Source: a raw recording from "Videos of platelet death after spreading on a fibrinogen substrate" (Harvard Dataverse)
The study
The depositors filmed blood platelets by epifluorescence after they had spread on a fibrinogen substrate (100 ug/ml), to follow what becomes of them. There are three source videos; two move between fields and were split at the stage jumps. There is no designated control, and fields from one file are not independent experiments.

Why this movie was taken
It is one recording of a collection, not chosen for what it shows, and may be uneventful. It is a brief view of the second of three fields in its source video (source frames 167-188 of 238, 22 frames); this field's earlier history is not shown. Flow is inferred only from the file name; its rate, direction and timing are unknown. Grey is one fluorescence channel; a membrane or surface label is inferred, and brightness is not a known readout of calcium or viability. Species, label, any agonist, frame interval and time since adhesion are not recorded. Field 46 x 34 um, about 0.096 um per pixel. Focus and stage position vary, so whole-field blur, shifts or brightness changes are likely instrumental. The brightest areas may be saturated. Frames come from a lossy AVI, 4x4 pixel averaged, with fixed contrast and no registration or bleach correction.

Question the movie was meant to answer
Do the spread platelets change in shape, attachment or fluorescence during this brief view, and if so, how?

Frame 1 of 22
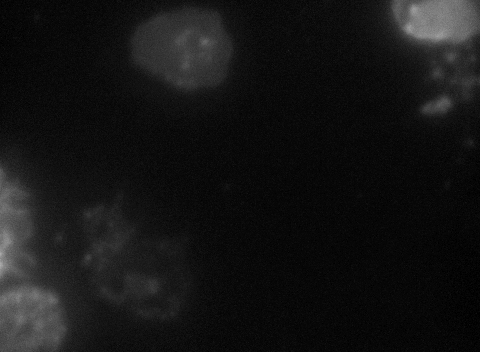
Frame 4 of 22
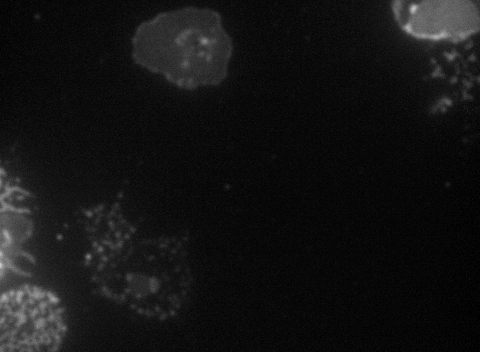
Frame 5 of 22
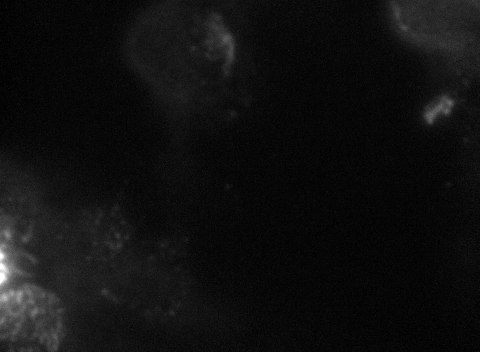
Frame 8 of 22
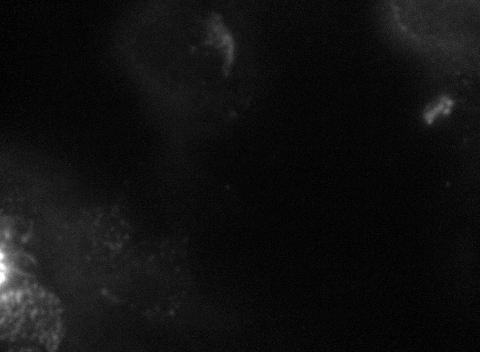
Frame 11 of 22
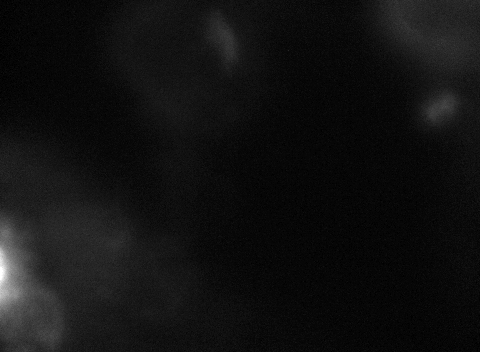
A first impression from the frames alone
Separate platelets lose their glass-bound membrane in the same single frame step. Seen: between frames 4 and 5 the isolated cell's sheet, the corner cell's bright body, the upper fingers and the footprint patch all vanish or turn to haze, while narrow spots and the rod remain sharp. None of it returns by frame 22. Known: a shared mechanical pull, solution exchange, osmotic step or light-induced damage can act on cells that do not touch, whereas each cell's own programme should scatter in time. Inference: a field-wide trigger is likely, possibly with a recording gap hidden between the two frames.

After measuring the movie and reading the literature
Separate platelets change together in one step
In one frame step, at least two platelets that do not touch lost their flat shape on the glass and haze began to widen around three parts of the field, but the cause is untested and part of the brightness loss is shared by specks of debris.

First, what counts against the finding. At step 4->5 the debris specks on the glass dim as much as the cells do (x0.48 summed, N=17), so brightness loss alone proves nothing about membrane. And no timestamp, flow or light log exists, so no cause can be tested.

What survives is shape. The isolated cell and the corner body, which do not touch, lose their pattern in this step: no rescaled, blurred or slightly shifted copy of frame 4 explains frame 5 (R2 0.22 and 0.15), although the same test explains the neighbouring steps and does much better on the true defocus at 10->11. That is 2 of 6 cell regions. The footprint patch probably changes too but fails its controls. The round cell, fingers and puncta change partly, and the round cell is still visible. "All spread platelets" is wrong.

Focus alone is excluded: two specks keep their width and place, the rod doubles, and haze appears outside the old outline. The membrane does not simply vanish. Around the isolated cell, the cluster and the corner, haze widens quickly at frame 5 and slowly later. Three fronts of similar apparent age argue against cells failing one by one during a long pause. But fitted onsets often fall before the still-intact frame 4, so missing time, or a fast first phase, is likely. Near-synchrony is inferred; synchrony within one true frame interval is not shown. The averaging cannot create the change; the excerpted video could hide a cut.

A related step occurs in field 3 of the same recording at 34->35, where 1 of 7 regions clearly loses its pattern and 5 change partly. The other 4 movies opened show none by eye. Field 3 was still attached after field 2 collapsed in source order, so a single dose to the whole coverslip fits poorly; a repeated or local disturbance, or light on one field, fits better. Light is weakened by field 1 staying attached for 152 frames. In field 3 a veil also enters at 27->28 while other cells stay attached.

The nearest published result I opened is synchronised ballooning within platelet aggregates, not between them; osmotic swelling of adherent platelets is also known. What is left as new is small: a near-common change in at least two separate spread platelets, cause unknown. I think an imposed disturbance is the likeliest (about 55%). Logs, timestamps and a sham-flow control would settle it.

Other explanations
1. Hidden gap or cut, cells failing independently inside it: about 20%. For: abrupt step; specks dim and one is lost; most onset fits precede frame 4. Against: 3 of 3 fronts of similar apparent age; no stage drift.
2. Light damage to the imaged field: about 15%. For: collapse is per field. Against: field 1 stays attached for 152 frames and 'bad' for 250 averaged frames; light doses unknown.
3. Exposure, label or focus change alone: about 5%. For: specks and cells dim alike. Against: rod doubles, haze appears outside the old outline, pattern lost beyond any rescale and blur.
4. Cell-to-cell signalling: about 4%. For: ballooning-like haze; synchrony is known within aggregates. Against: it was not seen between aggregates; no agonist or calcium known.

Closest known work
NEAREST, PMC5459805 (opened by passages): platelets within one aggregate balloon synchronously on collagen, and on fibrinogen in plasma where thrombin can form; not between aggregates. ADP and U46619 gave non-synchronised ballooning of washed platelets on fibrinogen. Same: several platelets swell together. Differs: here they are already spread, some do not touch, and agonist and calcium are unknown. Left as new: only a near-common change in at least 2 non-touching platelets, with no known cause.
PMC6012506 (opened by passages): hypotonic swelling and procoagulant spreading of adherent platelets. Same: a shared osmotic step swells platelets. Differs: no field-wide loss of a glass-bound sheet in the passages read.
PMC6717295 (not opened; abstract opening): histone H4 induces ballooning. Same: external factor. Differs: no abrupt common detachment in what was read.

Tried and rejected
Processing: 4x4 averaging and fixed contrast act alike on all frames and cannot make a one-step shape change; the excerpt or source AVI could hide a cut or pause at 4->5, and lossy compression and 8-bit saturation limit faint or bright values (this movie is not frame-averaged). No consecutive frames are identical. Defocus: speck widths and rescale-blur test. Stage shift. Uniform dimming alone: rod and outer haze brighten. Cell brightness loss as evidence: dropped, specks match it. Cell-selective dimming at 3->4: dropped. Patch shape test: inconclusive, poor controls. Gap length from specks: not separable from exposure or label loss. Square-root clock: loose bound only. Corner front at the lowest threshold failed and was not used. Haze in field 3 was not timed.

